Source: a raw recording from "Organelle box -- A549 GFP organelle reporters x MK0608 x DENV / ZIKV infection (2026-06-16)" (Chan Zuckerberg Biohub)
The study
Live human lung adenocarcinoma A549 cells carrying one GFP organelle marker and one mCherry virus reporter are filmed with or without dengue or Zika virus, and with MK-0608, an inhibitor of viral genome replication, or its solvent DMSO.

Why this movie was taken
It is one of 8 fields of the uninfected, MK-0608 (30 µM) well B1, a drug-only control for the DMSO and dengue wells. Fields may overlap and are not independent replicates. Top left: GFP-SEC61B (endoplasmic reticulum), a maximum projection that may not span the whole cell depth. Top right: label-free phase, one plane. Bottom left: mCherry pAL40, a dengue infection sensor; from general knowledge, such sensors sit in the endoplasmic reticulum and move into the nucleus when cut by the viral protease. Bottom right: merge, GFP green, mCherry magenta. Spinning-disk confocal, 0.353 µm per pixel, only 4 frames, at 0, 6, 12 and 18 h after the first; cells can move, divide or detach unseen between them. Fluorescence is reduced in size, at gamma 0.7 and fixed contrast; the brightest parts can saturate. Bleaching, drift and focus are uncorrected.

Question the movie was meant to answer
Without virus but with the drug, how do the cells, the endoplasmic reticulum marker and the sensor's distribution look over 18 h, and does anything change?

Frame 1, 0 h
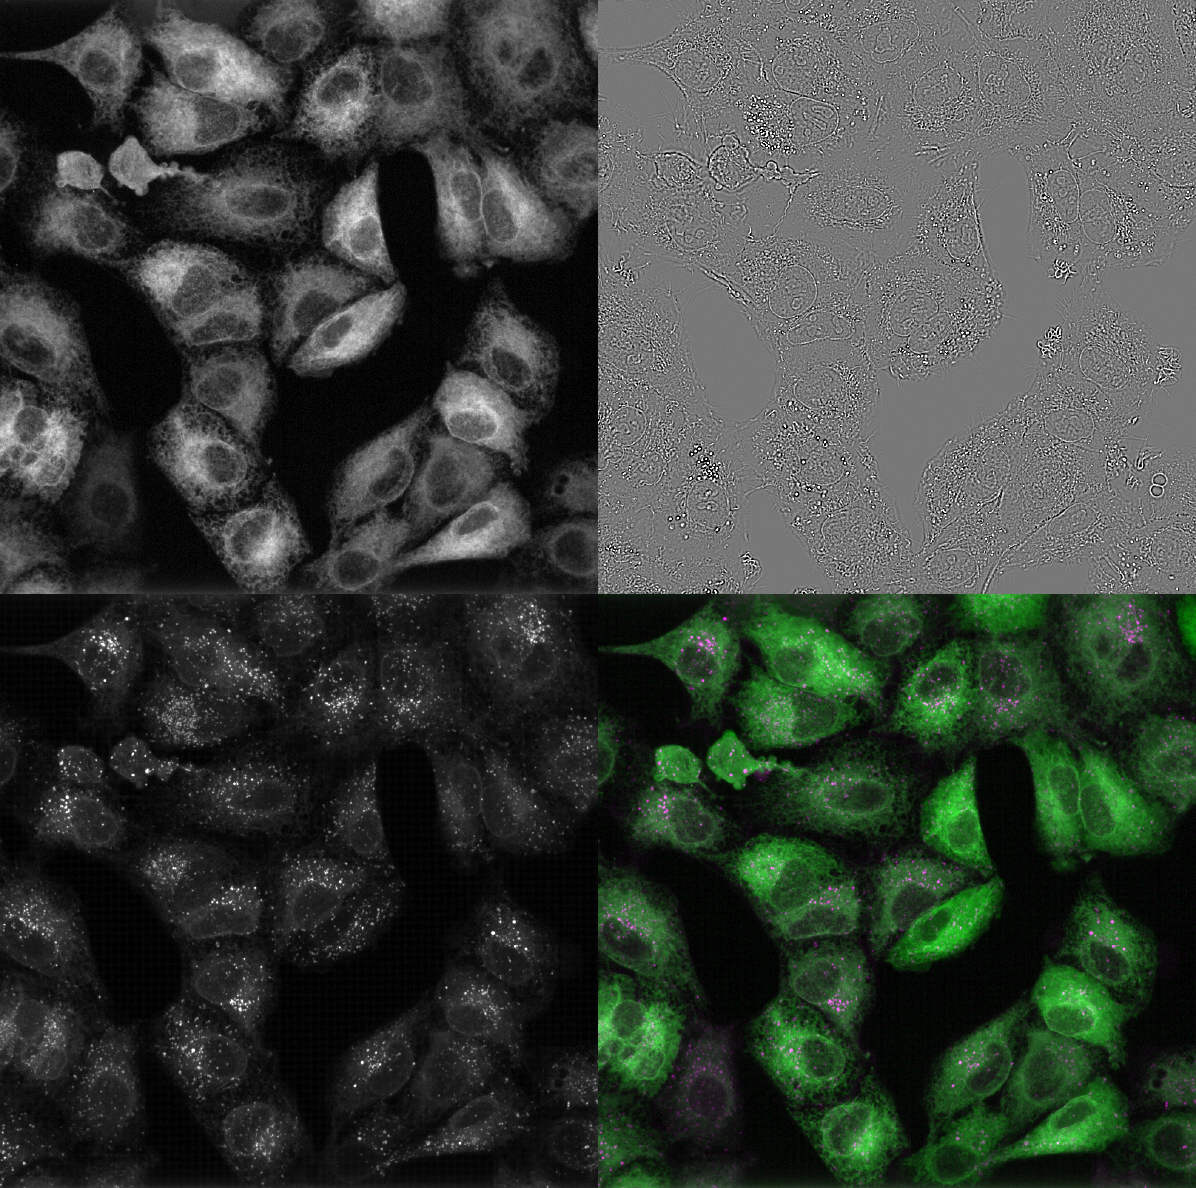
These A549 lung cells carry the translocon subunit SEC61B fused to GFP, which marks the endoplasmic reticulum (ER), where membrane and secreted proteins are made. The ER is continuous with the nuclear envelope, and dengue normally remodels it to house its replication. The mCherry sensor is probably held on the ER until the viral protease frees it to enter the nucleus, as in a similar published reporter (PMC9640912). MK-0608 is a nucleoside analogue that blocks the viral RNA polymerase. With no virus here, the field tests whether the drug alone disturbs cells, ER or sensor.

Most cells are spread and attached in a subconfluent layer, their ER dense beside the nucleus, lacy at thin edges and outlining the nuclear envelope. SEC61B level varies from cell to cell, probably through unequal expression. The sensor is uncut as far as its location shows: nuclei are not filled, and dim cytoplasmic and nuclear-rim signal fits ER retention. Its bright, often juxtanuclear puncta are probably mCherry surviving in lysosomes, since this protein resists acid quenching and its fluorescence persists there (PMC3931630), though aggregates or autofluorescence are possible. Two small, compact, blebbed cells, one trailing a beaded process, look retracted and may be dying, or be a newly divided pair. One SEC61B-rich cell encloses several rounded ER-lined compartments; the sensor also rims the larger ones, and both signals inside match those of a nucleus, so they are probably nuclear lobes or extra nuclei, not vacuoles. Without earlier frames, none of this can be attributed to the drug.

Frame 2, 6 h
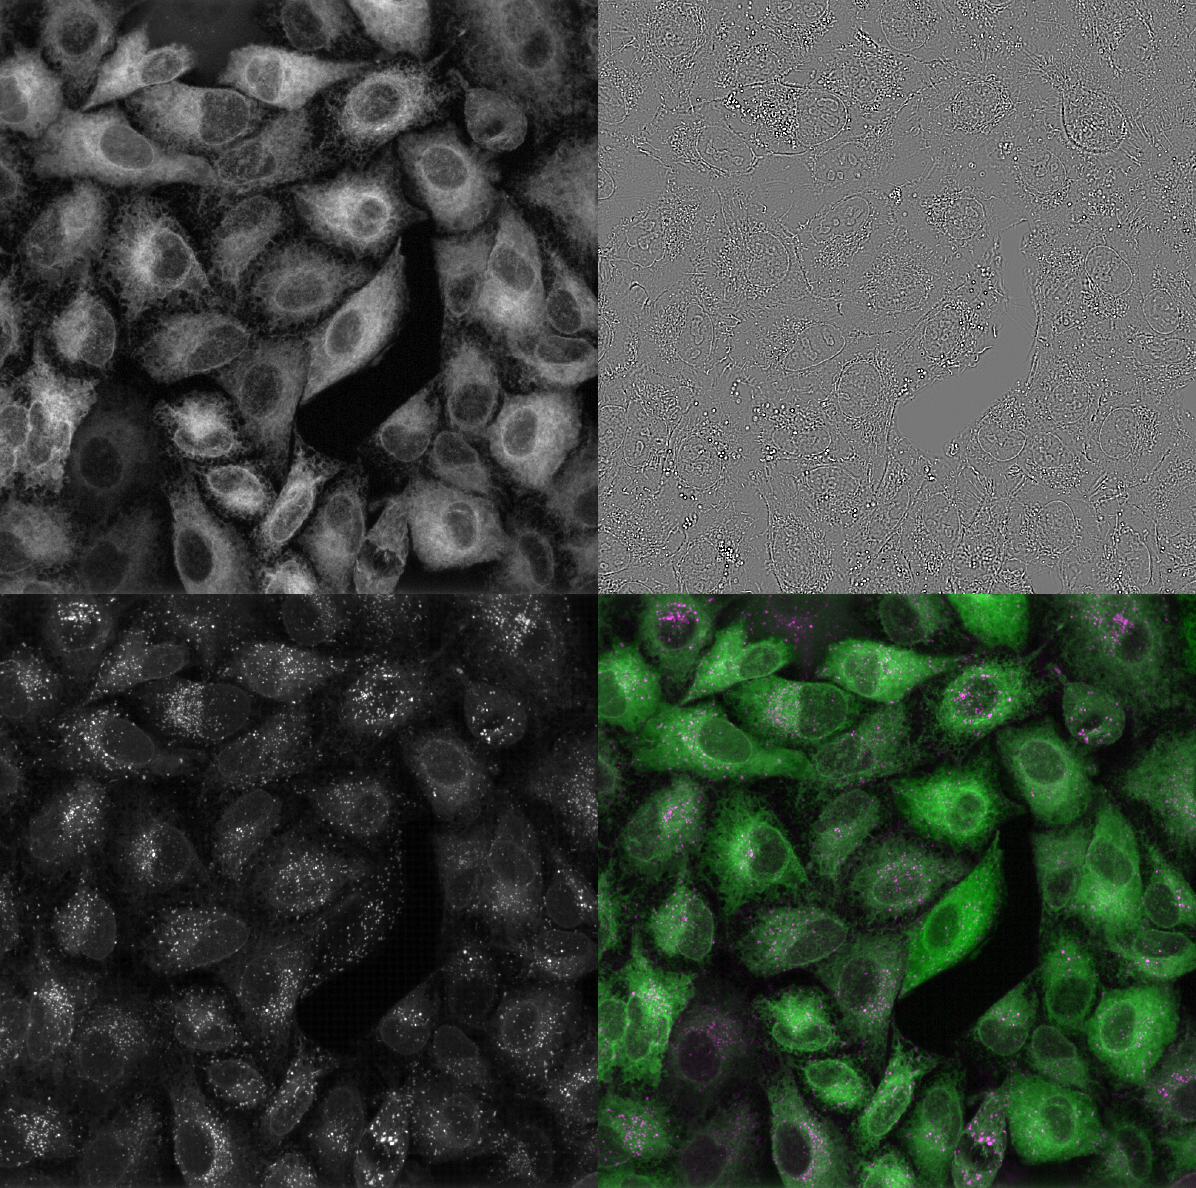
The A549 cells have filled most of the bare substrate in six hours, so under MK-0608 alone they can still spread, migrate and probably divide. Only one elongated cell-free gap remains, bordered by a stretched, SEC61B-rich cell. The field holds more cells, many of them smaller, while the dim cell and the large upper cell seen at 0 h stay roughly in place, so a shifted view is unlikely to explain this. By eye about 40 cells have become about 50, a rise near what division alone could give in a line that doubles in roughly a day, so inward movement need not be large.

Two cells are probably in mitosis. One beside the large upper cell has rounded to about 22 µm, with curved ER sheets around an irregular ER-free patch and fibres still tethering it. The other, below the gap, has its ER pushed back from a ragged central zone and no smooth nuclear envelope, with coarse sensor puncta scattered around it. Rounding from stress remains possible for either.

Elsewhere the ER keeps its dense perinuclear sheets, lacy edges and nuclear rim, with no general collapse. The sensor remains in puncta and a dim cytoplasmic and rim signal, and nuclei are not filled, as expected without viral protease. The two compact cells are no longer recognisable: they may have detached, died or respread. The SEC61B-rich cell with several ER-lined compartments persists, now around an elongated, lobed nucleus.

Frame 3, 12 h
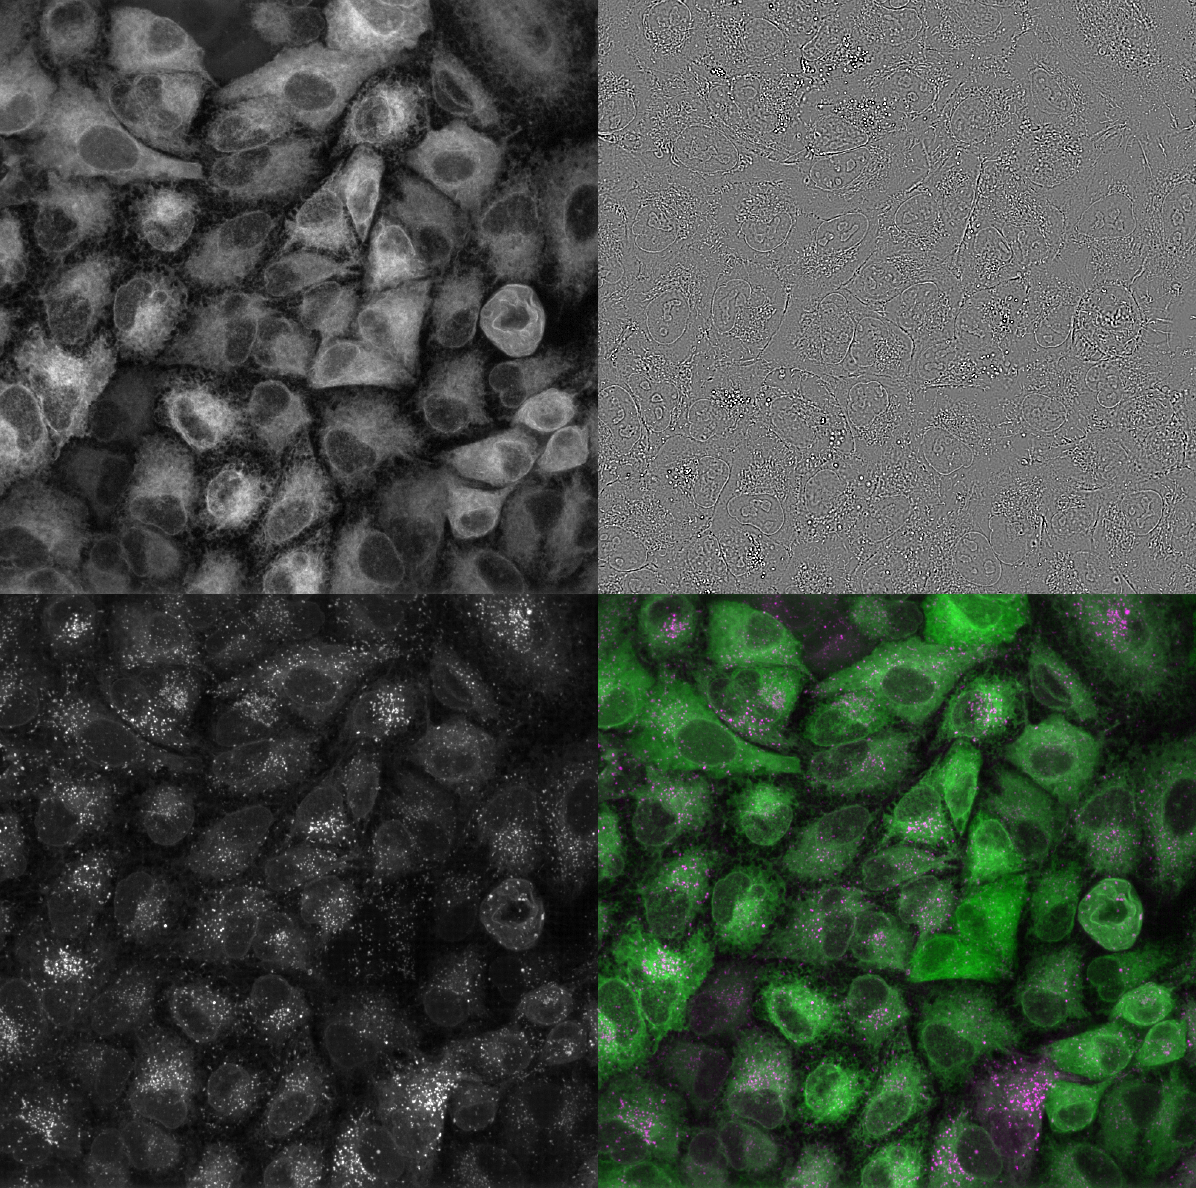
The A549 cells have closed the last gap and now form a nearly confluent, more crowded layer of about 65 cells, so MK-0608 alone has not stopped motility or growth over 12 h. At least two small SEC61B-rich cells occupy the former gap; they may descend from the bright cell that bordered it, but that lineage was not seen.

One cell has rounded up to about 22 µm and its ER has reorganised into a peripheral shell and curved sheets around an irregular ER-free centre. It is probably in mitosis, when ER is packed outside a membrane-free zone holding the spindle (PMC9066052), though rounding before death is possible. The sensor follows the same shell and inner ring, supporting ER retention. Several small, compact SEC61B-rich cells cluster just below it and may be recent daughters.

Elsewhere the ER keeps its reticular and nuclear-rim pattern, and nuclei remain unfilled by sensor. Where the ragged, coarse-puncta cell lay at 6 h, two touching interphase cells now carry similarly coarse puncta and are perhaps its daughters. One of them is sensor-rich but SEC61B-poor, the opposite of the pair in the former gap, which suggests that the two constructs vary independently. The SEC61B-rich cell with the lobed nucleus is probably still in its place, now with one evident nucleus and a denser cluster of bright sensor puncta beside it.

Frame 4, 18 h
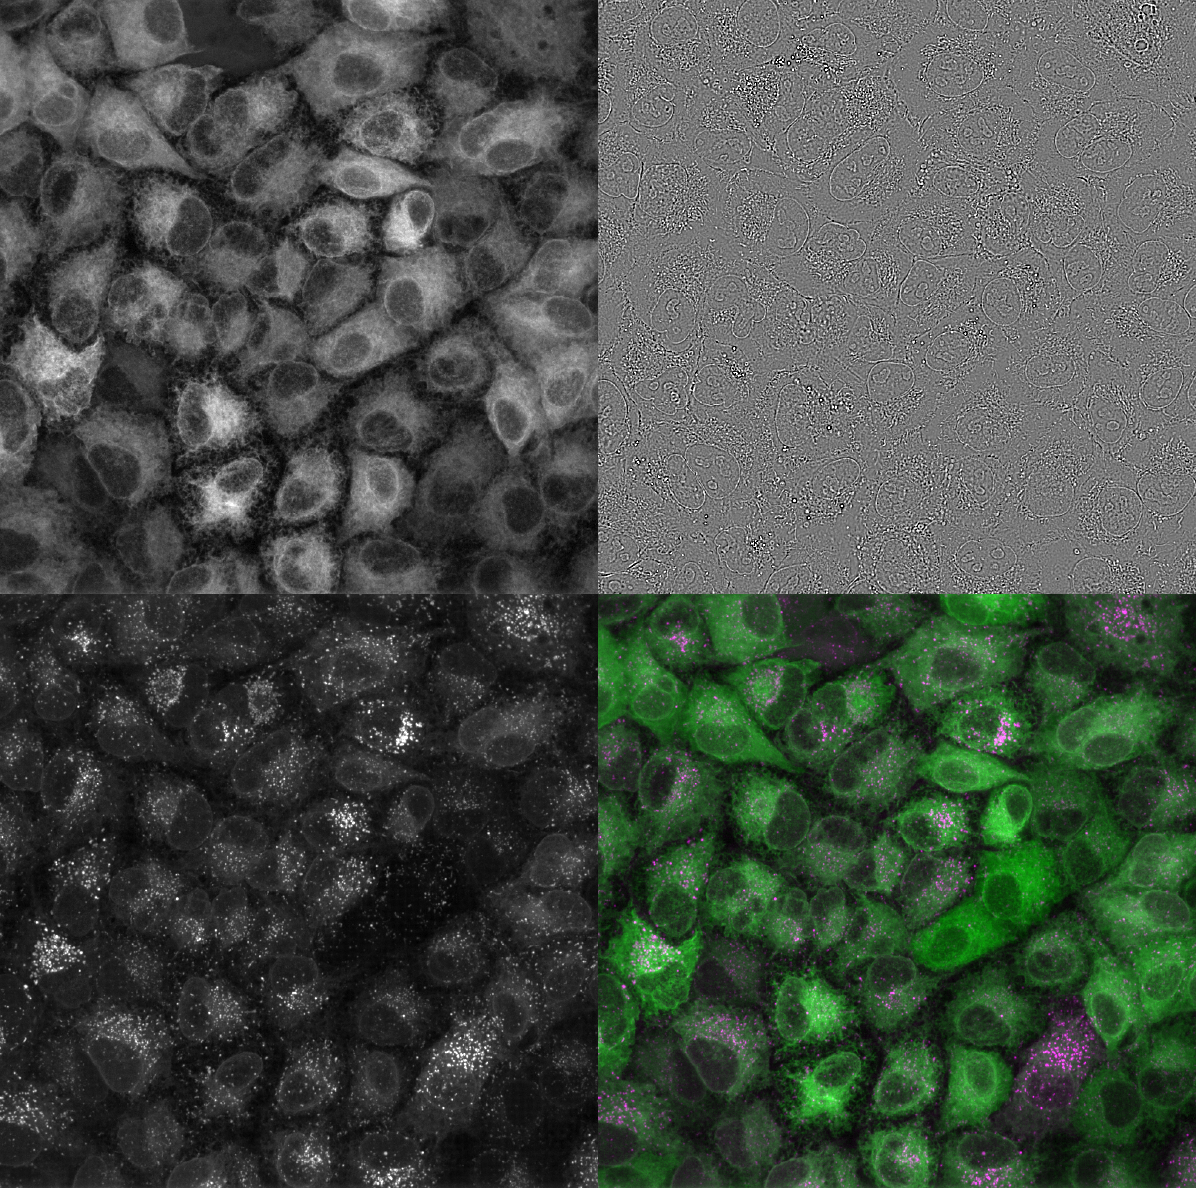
The layer stays nearly confluent while its A549 cells go on rearranging and cell number rises little, so 18 h of MK-0608 without virus has caused no evident widespread death or ER collapse. The rounded cell is gone, and two flattened interphase cells with ER-lined nuclei lie close to its former place. Both carry the fairly strong rim sensor signal it had, so they are probably its daughters, which favours mitosis over death, although division itself fell between frames. The small compact cells below it have apparently spread or moved, too far to trace singly.

The SEC61B-rich, sensor-poor pair persists in the former gap, and the sensor-rich, SEC61B-poor cell remains nearby, suggesting stable expression differences. Several cells now pack dense, bright sensor puncta beside the nucleus. They include an upper cell, probably the same as before, whose puncta merge into the largest cluster, and the SEC61B-rich cell followed from 0 h, whose cluster has become denser over the series. Lysosomal accumulation or clustering could explain this. Nuclei still exclude bright sensor, as expected without viral protease. Subtle drug effects, including slower division, need the DMSO wells.

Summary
In these uninfected A549 cells, GFP-SEC61B marks an ER running from the nuclear envelope through dense perinuclear sheets into lacy edges. The mCherry sensor, expected to stay on the ER unless viral protease cuts it, gives a dim cytoplasmic and nuclear-rim signal plus bright puncta, probably lysosomal. MK-0608 has no viral polymerase to block.

At 0 h about 40 cells are spread but subconfluent, with two compact, possibly dying cells and one with a lobed or multiple nucleus. By 6 h about 50 cells have filled most of the bare substrate, probably by migration and division together, and two are probably in mitosis. By 12 h about 65 cells have closed the last gap, and one rounded cell, its ER forming a shell around an irregular ER-free centre, is probably in mitosis. At 18 h two flattened cells near its former place are probably its daughters. The layer stays nearly confluent and keeps rearranging, with the ER network and nuclear rims intact and bright sensor still absent from nuclei.

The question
The movie answers this partly. All four frames show reticular ER, and no sensor fills a nucleus. This absence is informative: in a dengue-infected, DMSO-treated field of the same experiment, sensor fills most nuclei by 12 h and the ER condenses into bright masses beside them. The main change here is population growth and crowding, clearest from 0 to 12 h; individual cells also differ in ER brightness and puncta clustering. No widespread death or ER collapse is evident at 18 h, although the two compact cells at 0 h were lost from view.

Two uninfected DMSO fields show the same reticular ER, sensor puncta, unfilled nuclei and progressive gap closure, so none of these needs the drug. Mild effects cannot be judged: there is no pre-drug frame, the fields start at different densities, six-hour gaps hide most divisions and deaths, and fixed display contrast without bleaching correction prevents reliable intensity comparisons. One field also cannot represent the well.

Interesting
First, sensor puncta form tight juxtanuclear clusters in several cells, the largest in an upper cell at 18 h, while bright puncta over the whole field increase about in step with cell number. This could be lysosomal accumulation of mCherry, aggregation or autofluorescence. The clustering is clear; its cause is uncertain, but puncta in uninfected DMSO cells show that neither drug nor virus is required. Lysosome dyes, sensor-free cells and a lysosomal protease inhibitor would separate the explanations.

Second, a SEC61B-rich, sensor-poor cell beside the gap at 0 and 6 h is followed by two similar neighbours at 12 and 18 h, while a sensor-rich, SEC61B-poor cell lies nearby at both later times. Daughters could inherit independent expression levels of the two constructs. Confidence in the differences is high, in the lineage moderate. Minute-scale tracking and single-cell clones would test it, and would show whether low sensor expression hides infections.

Third, a large cell at the upper edge barely moves over 18 h while its neighbours become smaller and crowded. It could be polyploid or senescent; confidence is low, because it lies partly outside the field at later times. DNA content, senescence markers and comparison with DMSO would test this.

